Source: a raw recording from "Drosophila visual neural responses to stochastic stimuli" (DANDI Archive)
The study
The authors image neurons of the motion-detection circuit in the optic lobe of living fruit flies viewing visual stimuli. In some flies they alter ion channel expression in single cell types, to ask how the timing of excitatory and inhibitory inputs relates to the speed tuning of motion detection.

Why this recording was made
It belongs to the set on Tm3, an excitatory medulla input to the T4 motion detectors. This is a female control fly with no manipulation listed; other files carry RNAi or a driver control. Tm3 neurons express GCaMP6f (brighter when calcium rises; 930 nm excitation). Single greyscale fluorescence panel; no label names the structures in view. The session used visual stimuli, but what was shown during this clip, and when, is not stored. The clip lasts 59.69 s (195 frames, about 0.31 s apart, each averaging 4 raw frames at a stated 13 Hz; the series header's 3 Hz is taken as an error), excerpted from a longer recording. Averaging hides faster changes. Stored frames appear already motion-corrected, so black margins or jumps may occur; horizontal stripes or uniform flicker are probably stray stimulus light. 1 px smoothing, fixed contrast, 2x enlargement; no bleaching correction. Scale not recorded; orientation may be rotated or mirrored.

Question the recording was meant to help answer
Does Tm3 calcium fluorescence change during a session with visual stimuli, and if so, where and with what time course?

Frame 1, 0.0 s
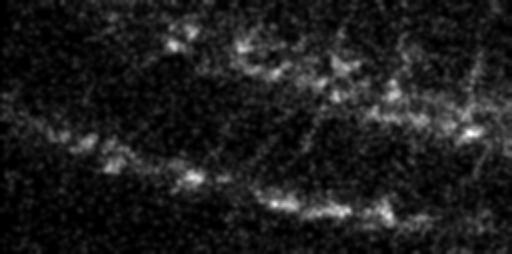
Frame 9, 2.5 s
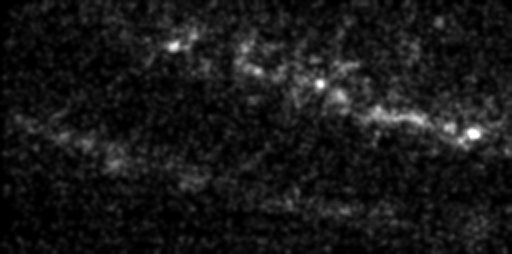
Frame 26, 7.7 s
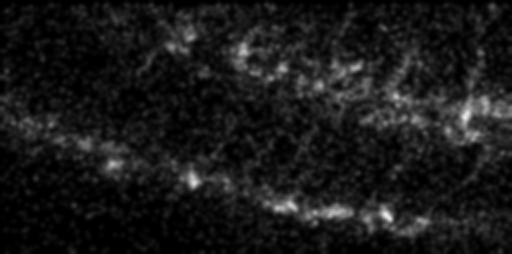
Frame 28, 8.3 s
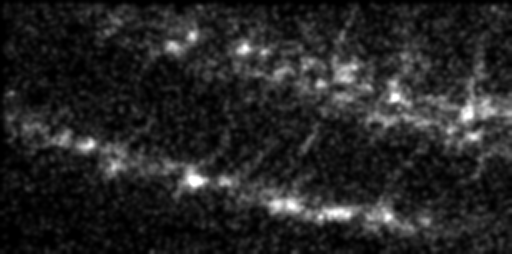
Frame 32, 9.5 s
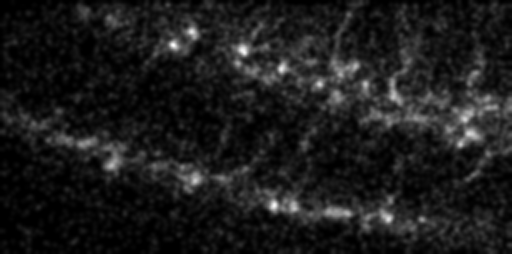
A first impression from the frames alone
The burst ending each active phase may be the first response to the quiet epoch, not the last response to the active one. Seen: a burst peaks at 1.5, 11.7, 21.5, 31.7, 41.8 and 52.0 s, then the thin stratum falls to its steady low level. Activity returns at 6.5, 16.6, 26.5, 36.6, 46.5 and 56.6 s. From burst to the next return takes 4.6-5.0 s, and from return to the next burst 4.9-5.5 s. Inference: if two 5 s epochs alternate, the burst falls close to the switch into the quiet epoch. Tm3, known as an ON cell, could be giving a transient response to that switch (for example to a uniform field brighter than the preceding image) and then adapting. A dip often precedes the burst by 1-2 s, which could enhance it. The stimulus record is missing.

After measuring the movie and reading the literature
End-of-activity flash is an ordinary last fluctuation
In this fly the motion-circuit cells do brighten just before each of six quiet spells, but the brightening is no larger than others during activity, here or in three other flies, so without the stimulus log nothing shows that it is a response to the change of stimulus.

The stimulus log, which alone could decide this, is missing, and the tests that can be run mostly go against a special burst.

Tm3 cells carry brightness increments towards the T4 motion detectors. In this control fly their calcium alternates between about five seconds of large shared fluctuations and about five seconds of low steady signal, period about 10.06 s. Each active spell ends with a peak, and the reader asked whether it is the first response to the quiet stimulus.

The peak times are right in 6 of 6 cycles. If epochs are equal, return of activity predicts the latency-matched switch about 0.1 s before each peak. An inner rim, bright and steady in quiet, reaches its plateau within one frame of the peak. Peaks are larger when the rim was lower beforehand (r = -0.81, n = 6, uncorrected). These points suit an ON step.

But the peaks are not special. They average 1.61, the same as mid-active maxima (p = 0.53). Over 24 cycles in four flies, one with slowpoke RNAi, 13 exceed their own mid-active median and the means match (p = 0.58). The test would have found an added transient of 0.3 of the active level in the main fly in 94% of simulations, and of 0.1 in the other three in 80%. An onset-based clock agrees, though it is imprecise in two flies. In 3 of 6 main-fly cycles the rise starts 0.5-0.8 s before the predicted switch. The rim-based filter tracks end peaks (r = 0.86) but serves mid-active peaks too and fails in quiet.

What is seen is a stimulus-timed end to activity, after a peak of ordinary size. The simplest account is that this peak is the last fluctuation before cut-off (about 65%). The amplitude test cannot exclude a switch response of ordinary size; I give about 45% that the switch contributes in some cycles of this fly. Cause, luminance and adaptation are untested. Averaging four raw frames (0.31 s) blurs peak and switch and could merge them or hide a brief transient; the excerpt leaves six cycles.

Even if true, it would be unsurprising: Tm3 follows luminance increments in noise (PMC8891015), and lamina inputs split luminance steps into transient and sustained parts (PMC8967382). The source paper could not be opened. Calcium at full rate aligned to logged switches, sorted by the luminance of the last frames, would settle it: a switch response should grow after dark endings and vanish after bright ones. The inner rim is clear in one movie only and may be another labelled cell or layer.

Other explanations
1. Reader's reading: an ON transient to the switch, regularly in this fly. About 25%; about 45% that it contributes to at least some cycles.
For: 6 of 6 peaks are close to the predicted switch. Peak is larger when the rim was lower (r = -0.81, permutation p = 0.025, n = 6; the other three versions of the test gave p = 0.058, 0.019, 0.021; none corrected for four tests). A rim-to-response filter fitted mid-active (R2 0.47) tracks the response around the switch (r = 0.86).
Against: the filter is not specific to the switch, fails in quiet (predicted 1.29, observed 0.56), and its r includes the shared decay. The amplitude relation includes regression to the mean. No added peak in 4 flies. Early rise in 3 of 6 cycles.

2. Rebound or release of suppression at stimulus end. About 5%. A consistent added peak in the cycling flies is not seen, but a small or ordinary-sized one is not excluded.

3. Movement or focus. About 3%. Shifts are under 2 px and the same elements stay visible in frames 69-75. One plane cannot fully exclude a small focal shift.

4. Stray stimulus light. About 1%: background is nearly flat.

5. Processing. Four-frame averaging and the excerpt do not create the cycle, but averaging (0.31 s) blurs the order of peak, rim step and switch, can merge an active fluctuation with a switch response, and the excerpt leaves only six cycles. Averaging might also hide a brief transient.

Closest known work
Nearest: PMC8891015 (passages opened). Tm3 voltage correlates positively with luminance under 60 Hz binary white noise. Same: Tm3 follows light increments in a noise stimulus. Differs: voltage, and no noise-to-uniform switch in the passages read. What would be left as new is only a response at the switch, which is not established here.
PMC8967382 (opened): L1 and L2 respond transiently to luminance steps; L1 and L3 carry sustained luminance signals. Differs: lamina cells.
PMC13211874 (opened): T4 full-field ON flash responses; Mi1 mapped with ternary noise. Differs: other cell types.
PMC8371135 (opened): noise and bar responses in T5 inputs; only distantly related.
PMC11450186 (opened): luminance gain in Tm neurons; no passage on Tm3 found.
Two ids tried from memory could not be opened.

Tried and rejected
- Aligning on the fall itself is biased towards a peak, so an onset-based clock was also used. That clock is poor in 15982188 and 15982275 (onset SD 0.38 and 0.30 s), which lowers their averages; the fixed grid is independent of it but is derived from the falls.
- The rim could not be replicated: 0-1.8% of bright pixels qualified in other movies.
- Rim minimum against peak size: suggestive, n = 6, confounded.
- Tight falls show only that the end is stimulus-timed.
- 15982188 darkens near 54 s, so its last cycles were trimmed.
- One script failed on syntax and was rerun.

